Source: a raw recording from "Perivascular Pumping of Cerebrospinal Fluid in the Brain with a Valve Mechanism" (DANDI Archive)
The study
The authors use two-photon microscopy in living mice to image penetrating branches of the middle cerebral artery at two depths (0 and 100 µm), with air puffs to the whiskers to study functional hyperemia, the blood-flow response to neural activity. They ask how arterial wall motion could pump cerebrospinal fluid along the spaces around these vessels.

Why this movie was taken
It is one of many recordings, not chosen for what it shows, and may be uneventful. Female C57BL/6JRj mouse 314, 87 days old, recording 9, depth 0 µm (upper plane). FITC dye in the blood makes vessel lumens bright, so their width reports vessel diameter; the vessel wall and surrounding fluid are not labelled. Single grayscale panel: the round profile near the centre is the penetrating artery in cross-section, with other, unnamed vessels around it. Protocol timing: baseline 0 to 30 s, air puffs 30 to 60 s, no stimulus 60 to 89 s. There are 178 frames about 0.5 s apart, each averaging 57 raw frames, so heartbeat pulsation is not resolved. Contrast is fixed; motion and bleaching are uncorrected; comb-like edges are a scan artefact. Scale is not recorded; the picture may be rotated or mirrored.

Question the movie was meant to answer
Does the artery's diameter change in relation to whisker stimulation, and if so, when and by how much?

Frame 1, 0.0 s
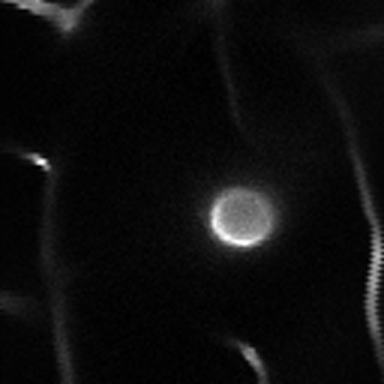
A penetrating branch of the middle cerebral artery is carrying blood from the brain surface down into the cortex, and at this plane it is cut nearly square across, giving an almost round lumen roughly six to seven times as wide as the thin vessels around it. FITC marks only the plasma, and it stays inside the vessels, as expected of an intact blood-brain barrier. Flowing red cells exclude the dye, so the grey core with a brighter rim probably reflects crowded cells at the centre and a plasma-rich layer along the wall; the rim's one-sided brightness may come from a slight tilt of the vessel or uneven flow.

The unlabelled wall holds smooth muscle whose tone sets the diameter. In other work, whisker deflection activates barrel cortex neurons, and the arterioles above them then widen, by about 8% on average in penetrating arterioles in one study [PMC8270975], as signals from neurons, probably with astrocytes and endothelium, relax this muscle. A widening artery would also squeeze the cerebrospinal fluid space around it, which is the pumping step the authors are testing.

Now, before any puff, the artery is in its baseline state: its smooth outline shows no local constriction. A single frame cannot reveal its tone or spontaneous vasomotion, so this width serves as the starting reference.

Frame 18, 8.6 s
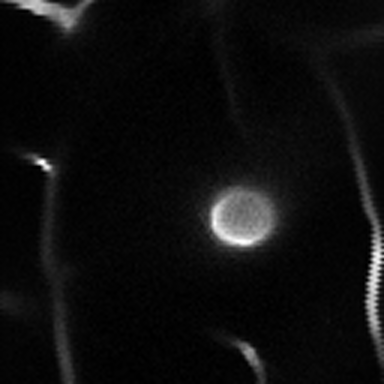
The artery slowly widens and then narrows again, without any stimulus. Its lumen grows to about 2% wider than at the start by 5.5 to 7 s and is back to the starting width by 8.6 s, so the two end points alone hide the change. The rise is gradual and the thin vessel beside the artery is nearly steady during it, which fits weak spontaneous vasomotion, as smooth muscle tone drifts over seconds. The last part of the fall is less certain. At 8.6 s the artery slides slightly sideways, the thin vessel brightens by about a third within half a second, the long far-side vessel also brightens and the blurred one at the field edge fades, so the tissue probably shifted through the focal plane. The brighter rim stays on the same side, so it is a stable feature of this vessel.

In the very bright short segment, plasma signal disappears abruptly at 4.5 s, leaving two dim spots with a gap, and refills from 7.5 s. No other vessel changes at 4.5 s, so this is local, probably red cells or a slower white cell displacing plasma for about three seconds.

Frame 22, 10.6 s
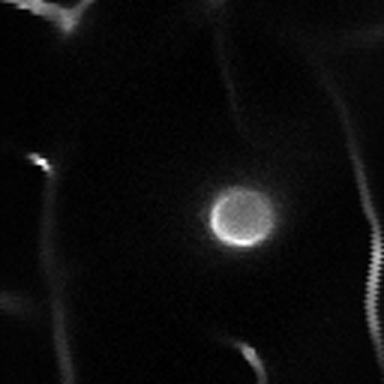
The artery settles after its first slow swing in width. Its lumen stays round and within about half a percent of its 8.6 s width, so the earlier widening has fully reversed and tone is steady for these two seconds.

The thin vessel beside the artery dims steadily over the interval while its width holds, reversing its earlier brightening. A rising share of red cells, which exclude the dye, could do this without any change in vessel tone. However, the long far-side vessel also fades while the blurred one at the field edge becomes clearer, so the tissue is more likely drifting back through the focal plane. Bleaching or dye loss fits poorly, because the artery does not fade in parallel and one vessel gains signal.

The very bright short segment dims again around 9.1 to 9.6 s and recovers by 10.1 s. This repetition fits intermittent passage of blood cells, though slight motion through the plane could also produce it.

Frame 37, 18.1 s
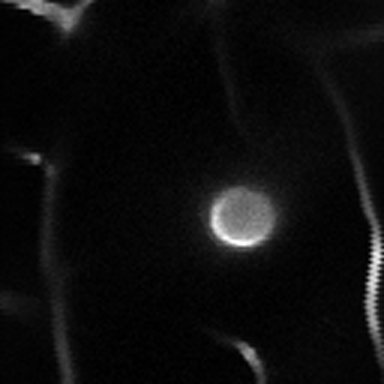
The artery makes a second, smaller slow swing with the whiskers still unstimulated. Its lumen is about 1.3% wider around 15.5 to 16 s than at 10.6 s and has lost roughly half of that by 18.1 s. The change is small but builds over several seconds, as weak spontaneous vasomotion would.

The very bright short segment changes more lastingly. It dims by 12.1 s, and from about 12.6 s its brightest point lies farther from the junction with the neighbouring vessel and stays there. The thin vessel beside the artery and the blurred one at the field edge are steady as this happens, so a tissue shift is a poor explanation. A blood cell lingering near the junction, which would exclude plasma there, fits better.

The thin vessel beside the artery brightens gradually from about 14 s, by some 40% by 18.1 s, without clearly widening. The long far-side vessel brightens too and the blurred one at the field edge fades, which suits a slow drift through the focal plane and gives no evidence of dilation.

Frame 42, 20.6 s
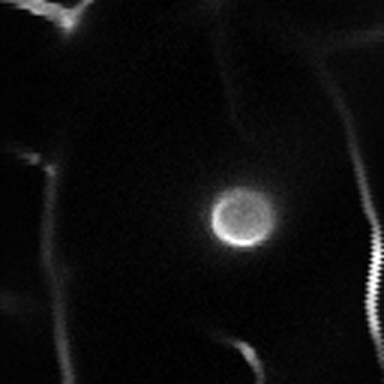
The artery tightens very slightly, still within baseline. Its lumen is about 1.5 to 2.5% narrower at 20.1 to 20.6 s than at 18.1 s, with opposite edges moving inward. A small rise in smooth muscle tone, as in spontaneous vasomotion, would do this. No puff has been given, so it cannot be a whisker response. The sharpest step, at 20.1 s, comes as the whole profile slides sideways, so tissue motion probably adds to it.

The brighter rim also looks more continuous around the core at 20.6 s. This fits a plasma-rich layer exposed more evenly along the wall, though a similar, weaker ring at 18.6 s shows that it fluctuates.

The very bright short segment dims at its far end while the junction end brightens, partly undoing the change seen since about 12.6 s. A cell stall that cleared or a focal shift could explain it. The thin vessel beside the artery brightens by about a quarter without widening while the blurred one at the field edge fades, as at 8.6 s, so a focal shift is likely.

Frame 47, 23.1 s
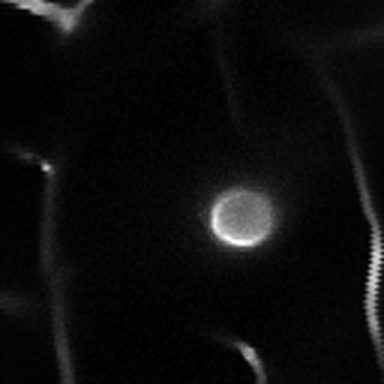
The artery holds the slightly narrower width it reached at 20.1 s, still in unstimulated baseline. Its lumen at 23.1 s matches 20.6 s within about 1%, so the tightening has lasted three seconds and was not a single-frame error. Together with the slow widenings around 6 and 16 s, it shows that this artery's tone drifts by a few percent on its own. The more continuous rim seen at 20.6 s fades on its weaker side while the outline stays put, so it was probably a passing change in the plasma layer or focus.

The thin vessel beside the artery dims steadily from about 21 s without narrowing. The long vessel on the far side also fades, and the blurred one at the field edge becomes clearer. This repeats the 8.6 to 10.6 s pattern and again suits a small focal shift better than a local hematocrit change.

The short segment behaves differently: its junction end brightens abruptly between 22.1 and 22.6 s, then contracts to a small bright spot. Such a sudden local change fits plasma refilling as a blood cell moves on, making a cleared stall more plausible than before, though tissue motion remains possible.

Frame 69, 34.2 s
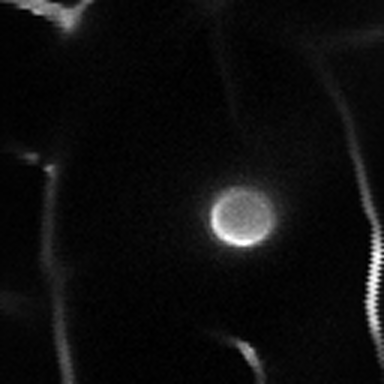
The artery begins to widen about 3 s into the air puffs. For the rest of baseline its lumen stays within about 1% of its 23.1 s width and is slightly narrower, at its lowest so far, at 32.2 to 32.7 s. It then gains 1 to 2% by 33.7 to 34.2 s, mainly on the side with the weaker rim. This could be the first relaxation of smooth muscle, and the delay matches companion recordings from this study, in which widening starts about 2.5 to 3.5 s after nominal puff onset. The change is still no larger than the baseline drift. A strong response would show by now: two of those recordings had already widened by about 10% at this time.

The thin vessel beside the artery brightens markedly by 34.2 s without widening, the long far-side vessel also brightens and the blurred one at the field edge fades, so the tissue is again shifting through focus. The same shift at 8.6 and 20.1 s came with a narrower artery, so focus does not easily explain the widening.

The short segment is mostly two spots with a dark gap, refilling briefly near 26 s and at 31.2 s, which fits intermittent blood cells.

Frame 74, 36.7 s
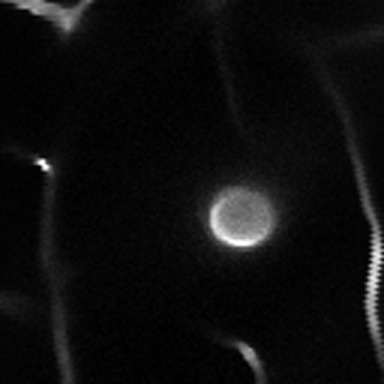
The artery goes on widening, nearly 7 s into the puffs. Its lumen gains about another 2% between 34.2 and 36.7 s, making it some 3% wider than at 32.5 s, with edges moving outward all round, most on the side away from the bright rim. The rise is smooth over about 4 s and roughly twice as fast as any 3 s rise in baseline, so smooth muscle has probably relaxed a little. Its timing suits a weak whisker response, but the width reached is no greater than the spontaneous peak near 6 s, so one trial cannot prove the link.

The thin vessel beside the artery dims from about 35.2 s while keeping its width. The long far-side vessel fades too, and the blurred one at the field edge becomes clearer, so the focal shift seen at 34.2 s is reversing. The artery keeps widening through this reversal, which further argues against focus as the cause.

The short segment switches almost every half second between two spots with a dark gap and a brighter junction, which is brightest at 36.7 s. Rhythmic tissue motion, perhaps from breathing sampled too slowly, is as plausible as blood-cell passage, though three cycles cannot settle it.

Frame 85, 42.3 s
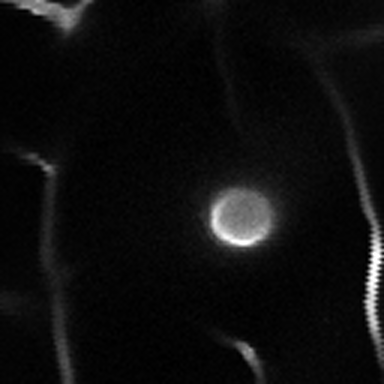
The artery loses its small widening while the puffs continue. Its lumen narrows steadily from about 37 s and is about 2.5% narrower at 42.3 s than at 36.7 s, with edges moving inward all round. Smooth muscle is probably regaining tone. The widening therefore lasted only about 6 to 7 s and did not build into a sustained functional hyperemia.

The thin vessel beside the artery stays dim until about 40 s, then brightens in steps by 42.3 s without clearly widening. The blurred vessel at the field edge fades as this happens, again suiting a focal shift. The artery was already narrowing before that shift, so focus explains at most the last part.

The short segment shows two spots at both 38.7 and 39.2 s, fills brightly at 40.7 to 41.2 s and is dim again by 41.7 s. The half-second alternation noted earlier therefore does not hold, weakening the breathing idea and leaving irregular blood-cell passage or tissue motion.

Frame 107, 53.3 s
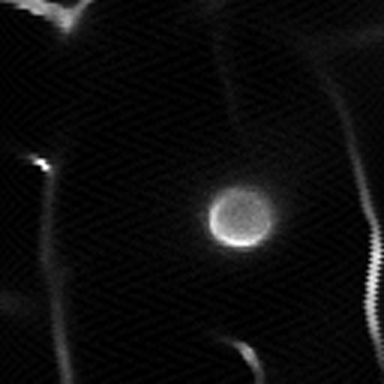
The artery stays tight for about 8 s, then widens quickly some 22 s into the air puffs. After a further slight narrowing, with a sideways slip at 43.3 s, its lumen sits at its narrowest of the recording so far, about 2 to 3% below the baseline average, until 51.3 s. It then gains about 4% by 53.3 s, rising at each of four successive time points. No earlier change is this fast, so smooth muscle has probably relaxed. The largest outward movement is on the bright-rim side, partly because the tissue slides that way. The rise begins before faint interference appears in the picture and before any focal shift, so neither is its source. It could be a second, delayed whisker response or a spontaneous dilation.

The thin vessel beside the artery jumps in brightness at 43.3 s as the blurred one at the field edge fades, then dims gradually at constant width until 51.3 s, suiting a sudden focal shift and slow return.

The short segment fills and empties irregularly: bright near 46, 48.3, 50.8 and 53 s, and dark between. This fits intermittent blood cells or tissue motion.

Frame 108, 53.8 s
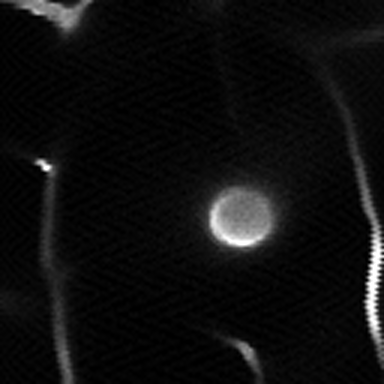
The artery keeps the wider lumen it has just reached, nearly 24 s into the air puffs. Its width at 53.8 s is within about 1% of that at 53.3 s, still some 3% above its 51.3 s width. Half a second is too short to tell whether the relaxation of smooth muscle is still building.

The brain tissue has probably shifted through the focal plane, perhaps because the mouse moved. The thin vessel beside the artery brightens abruptly by about a third without clear widening, and the long far-side vessel brightens too. At the same time, the blurred vessel at the field edge and the faint one above the artery fade, while a faint branch near the upper end of the thin vessel sharpens. Such opposite changes within half a second suit a focal shift better than altered plasma content, though fewer red cells could add to the thin vessel's brightening. The artery widened before this shift, and similar shifts at 8.6, 20.1 and 43.3 s came with slight narrowing, so focus is a poor explanation for the widening.

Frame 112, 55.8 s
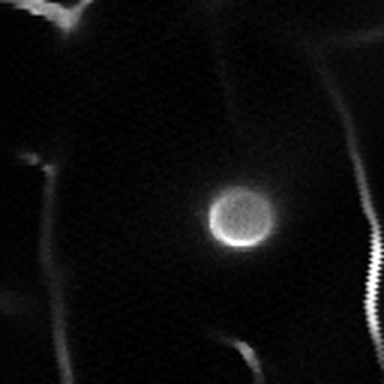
The artery stays dilated almost 26 s into the air puffs and is still widening slightly. Its lumen is about 1% wider at 55.8 s than at 53.3 to 53.8 s and about 4 to 5% wider than around 50 s, with outward movement on opposite sides. Smooth muscle relaxation has therefore lasted at least 3 s, which argues against a momentary measurement error.

The short segment holds a compact, bright plasma signal through 54.8 s, then loses it within a second, leaving a bright junction end at 55.3 s and only two dim spots with a gap by 55.8 s. The long vessel it joins fades by about a third over the same interval. The thin vessel beside the artery stays bright and the blurred one at the field edge barely changes, so the tissue has not shifted back through focus. A local cause fits better: blood cells entering this junction would displace plasma from both vessels. Red cells cannot be seen directly, so this remains a guess.

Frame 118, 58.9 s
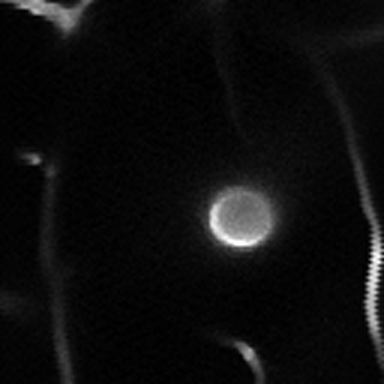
The artery is finishing the air-puff period at its widest of the recording so far. Nearly 29 s into the puffs its lumen is round, within about 1% of its 55.8 s width on average, and about 4 to 5% wider than near 50 s. Since that puff-period trough was itself below baseline, this is only about 1.5 to 2% above the baseline average and equals the spontaneous peak near 6 s. Relaxation of smooth muscle is thus clear against the preceding seconds, but modest overall.

The tissue is probably drifting back through the focal plane. The thin vessel beside the artery dims along its length, most clearly by 58.9 s, at constant width, and its upper branch blurs. Meanwhile the faint vessel above the artery becomes easier to follow and the blurred one at the field edge clearer. This is the reverse of the 53.8 s change, although more red cells could add to the thin vessel's dimming. The artery does not narrow as focus returns, so focus is not what made it wider.

The short segment keeps its gap between two spots throughout, and its outer spot brightens by 58.9 s, fitting displaced plasma or this drift.

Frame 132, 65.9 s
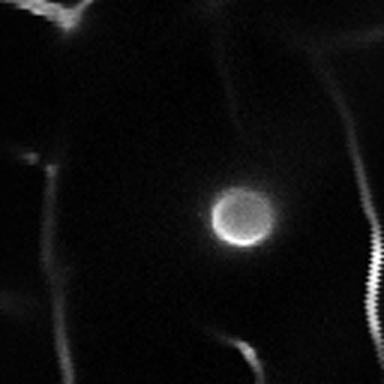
The artery gradually regains tone as the air puffs end. Its lumen is still near its widest at 59.9 s, then narrows over the next several seconds and is about 3 to 3.5% narrower at 65.9 s than at 58.9 s, mainly because the bright-rim side moves back inward. A slow return after a quick rise is the usual course of an arteriole dilation as smooth muscle recovers. The timing, just after the last puff, fits an end of stimulation, but a spontaneous dilation could fade over the same seconds.

The thin vessel beside the artery is dim at about 60 to 64 s, then brightens by 65.9 s without widening, while the long far-side vessel brightens and the blurred one at the field edge fades, again suggesting a focal shift. The final step of narrowing coincides with this and with a sideways slip of the artery, so part of it may be motion; most of the narrowing came earlier, while focus was steady.

The short segment fills brightly from about 62 to 64.5 s, then by 65.9 s is down to two dim spots with a gap, fitting intermittent blood cells or tissue motion.

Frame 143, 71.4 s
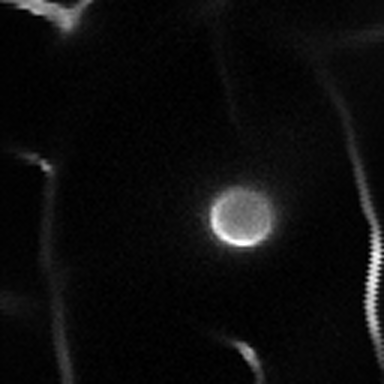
The artery holds its regained tone about 11 s after the last air puff, with neither a delayed dilation nor a further constriction. Its lumen stays round and within about 1% of its 65.9 s width, and at 71.4 s the profile has moved back sideways, which is tissue motion rather than wall motion. The width sits about 1% below the baseline average, close to its value at the end of baseline, so the earlier dilation is fully over and no clear undershoot follows it.

The thin vessel beside the artery stays bright until about 69 s, then dims modestly at constant width, and the long far-side vessel also fades. A shared fade again suits a small focal shift, although more red cells could contribute.

The short segment keeps its gap for most of this time, apart from a brief brightening at the junction at 66.4 s, then by 71.4 s forms a faint continuous streak brightest at the junction. Plasma refilling after a blood cell moved on, or tissue motion, could explain this.

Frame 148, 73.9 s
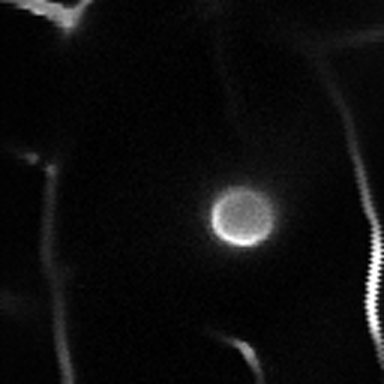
The artery keeps its tone about 14 s after the last puff. Its lumen at 73.9 s is within about 1% of its 71.4 s width, and both side edges move slightly the same way, so the tissue shifts while the wall stays nearly put. The narrower width reached by 65.9 s therefore persists without deepening, which suits a return to resting tone.

The thin vessel beside the artery changes little until 73.4 s, then brightens abruptly without clear widening. As in the 53.8 s event, the faint vessel above the artery and the blurred one at the field edge fade slightly while the branch near the thin vessel's upper end becomes a little clearer, so a focal shift is again likely. The artery reads slightly narrower with it, not wider, which again shows that such shifts do not create its widenings.

The short segment loses its continuous streak by 71.9 s and keeps a dark gap through 73.9 s, fitting a blood cell lingering there, or tissue motion.

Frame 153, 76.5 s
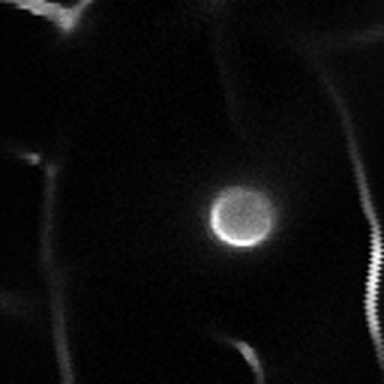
The artery keeps its tone more than 16 s after the last puff. Its lumen stays round and within about 1% of its 73.9 s width. By 76.5 s both side edges have moved slightly the same way, so the vessel shifts without its wall tightening or relaxing. No late response or vasomotion cycle appears.

The tissue is probably settling back through the focal plane after the abrupt shift at 73.9 s. The thin vessel beside the artery dims gradually at constant width and its upper branch blurs, while the faint vessel above the artery becomes easier to follow. This quick change and slower return resembles the 53.8 to 58.9 s sequence, perhaps a brief movement of the mouse followed by relaxation of the brain. More red cells could add to the dimming but would not explain the opposite change above the artery.

The short segment keeps its dark gap, while its outer spot brightens and its junction end dims by 76.5 s, fitting a lingering blood cell or this same drift.

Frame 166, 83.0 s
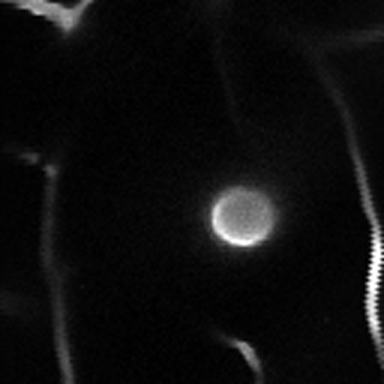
The artery shows no delayed dilation or undershoot 23 s after the last puff. Its lumen drifts about half a percent wider by 80.0 s, then reads about 1.5% narrower from 82.5 s. By 83.0 s both side edges have moved the same way, so most of that step probably belongs to a shift of the vessel, though a slight tightening of its wall cannot be excluded.

The thin vessel beside the artery dims a little further until about 81 s, then brightens over the next two seconds without clear widening. The faint vessel above the artery and the blurred one at the field edge fade as this happens, so another small focal shift is likely. Because such shifts also occurred in baseline and continue well after the puffs, they need not be whisker-evoked movement. Fewer red cells could still add to the brightening.

The short segment keeps its dark gap, but its outer spot dims while the junction end brightens, reversing the 76.5 s pattern. Plasma redistributing around a lingering blood cell, or the same shift, could explain this.

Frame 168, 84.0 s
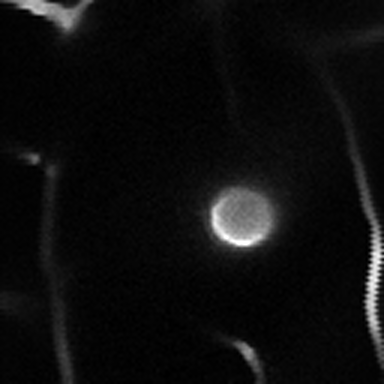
The artery keeps its tone 24 s after the last puff. Its lumen stays round and within about 1% of its 83.0 s width, and by 84.0 s both side edges have moved back slightly the same way, so the vessel shifts without its wall tightening or relaxing.

The thin vessel beside the artery loses most of the brightness it gained by 83.0 s, mainly between 83.0 and 83.5 s and without narrowing, while its upper branch blurs. The long far-side vessel fades with it and the blurred vessel at the field edge becomes clearer by 84.0 s, so the tissue is probably moving back through the focal plane. However, the faint vessel above the artery does not sharpen as it did in earlier returns, so a rising share of red cells in the thin vessel could also contribute.

The short segment again switches its bright point, from the junction to the outer spot across an unchanged gap, as at 76.5 s. The outer spot dims and brightens with the focal shifts through much of the recording, so this exchange leans toward tissue motion, whereas the gap itself may still be a lingering blood cell.

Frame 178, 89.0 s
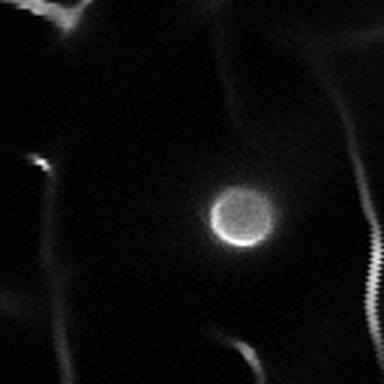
The artery ends the recording at resting tone, 29 s after the last puff. Its lumen stays round and drifts about 1% wider from 84.0 to 89.0 s, back to the baseline average, so no delayed dilation or undershoot appears. Across the whole movie its width ranged over about 5%. The fastest changes, of about 3% from 32.7 to 36.7 s and 4 to 5% from 51.3 to 58.9 s, were widenings during the puffs. Slower drifts in baseline covered nearly the same range, so one trial cannot tie them firmly to the whiskers. Wall motion of this size would displace little cerebrospinal fluid.

The short segment keeps its dark gap until 85.5 s, fills partly at 86.0 s, and from 87.0 s regains bright plasma that mostly remains, with a dip at 88.0 s. A lingering blood cell moving on would do this. The artery and the other vessels show no comparable jump, so tissue motion alone is a weak explanation, although the thin vessel beside the artery dims slightly by 89.0 s.

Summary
A penetrating branch of the middle cerebral artery carries blood down into the cortex, and smooth muscle tone in its unlabelled wall sets the lumen width. In other work, whisker-driven neural activity relaxes this muscle, raising flow and squeezing the fluid space around the vessel. Here the lumen stayed round and its width ranged over about 5%. In baseline it drifted slowly, from about 2% above its average near 6 s to 1 to 2% below it from 20 s. During the puffs it widened by about 3% from 32.7 to 36.7 s, narrowed to 2 to 3% below baseline from 43 to 51 s, then widened by 4 to 5%, mostly within 2 s, and stayed wide from 53 to 60 s. It narrowed again over the next 6 s and stayed within about 2% of baseline, with no delayed dilation or clear undershoot.

The small vessels changed in brightness without clear widening. The thin vessel beside the artery brightened while others faded, in steps at about 8.6, 20, 34, 43, 53.8, 66, 74 and 83 s, so the tissue probably shifted through focus repeatedly, on top of a slow focal drift. The short bright segment lost and regained plasma signal within half a second, often when other vessels were steady, fitting intermittent blood cells.

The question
The movie answers this partly. The artery's diameter does change during the puffs, twice, but modestly: about 3% starting about 3 s after puff onset, and about 4 to 5% starting about 22 s after. Both rises are at least twice as fast as any in baseline or afterwards, and neither is explained by focus, because most focal shifts came with a slightly narrower reading. However, the peaks stand only 1 to 2% above the baseline average, no higher than a spontaneous peak near 6 s, and the lumen averages slightly narrower over the whole puff period than before. A weak whisker response is therefore plausible, with spontaneous vasomotion as the alternative.

A strong response is excluded. In another recording of what appears to be the same artery the lumen widened by about 9% during the puffs and 11% just after them, and in a deeper one from this mouse by 12 to 14%. The vessel can therefore dilate, and the small change here probably reflects variation between trials. In other work single-trial responses can be small beside spontaneous fluctuations [PMC8270975]. One trial without a neural, whisker or arousal readout cannot show the cause.

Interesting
1. The artery's second widening is fast, late and about as large as the drop before it. It may be a delayed response to continued puffs, or a dilation that follows a change in arousal or movement. Confidence is high that it happened and low about its cause. Repeated trials with whisker and body video would test it.

2. The tissue shifts through focus every 8 to 14 s, before, during and after the puffs, often stepping within a second and returning over several. The brain may be displaced by body movement and relax slowly, which could itself move cerebrospinal fluid. Confidence is moderate for the shifts and low for their cause. Body tracking with fast volumetric imaging would test it.

3. The short segment keeps a gap almost continuously from about 67 to 85.5 s before refilling by 87 s. A red or white cell may be stalling near the junction; in other work most capillary stalls in mouse cortex last under 8 s [PMC10495839], so this would be a long one. Confidence is low to moderate, because its outer end also follows focus. Fast line scans with labelled leukocytes and a small focal stack would test it.

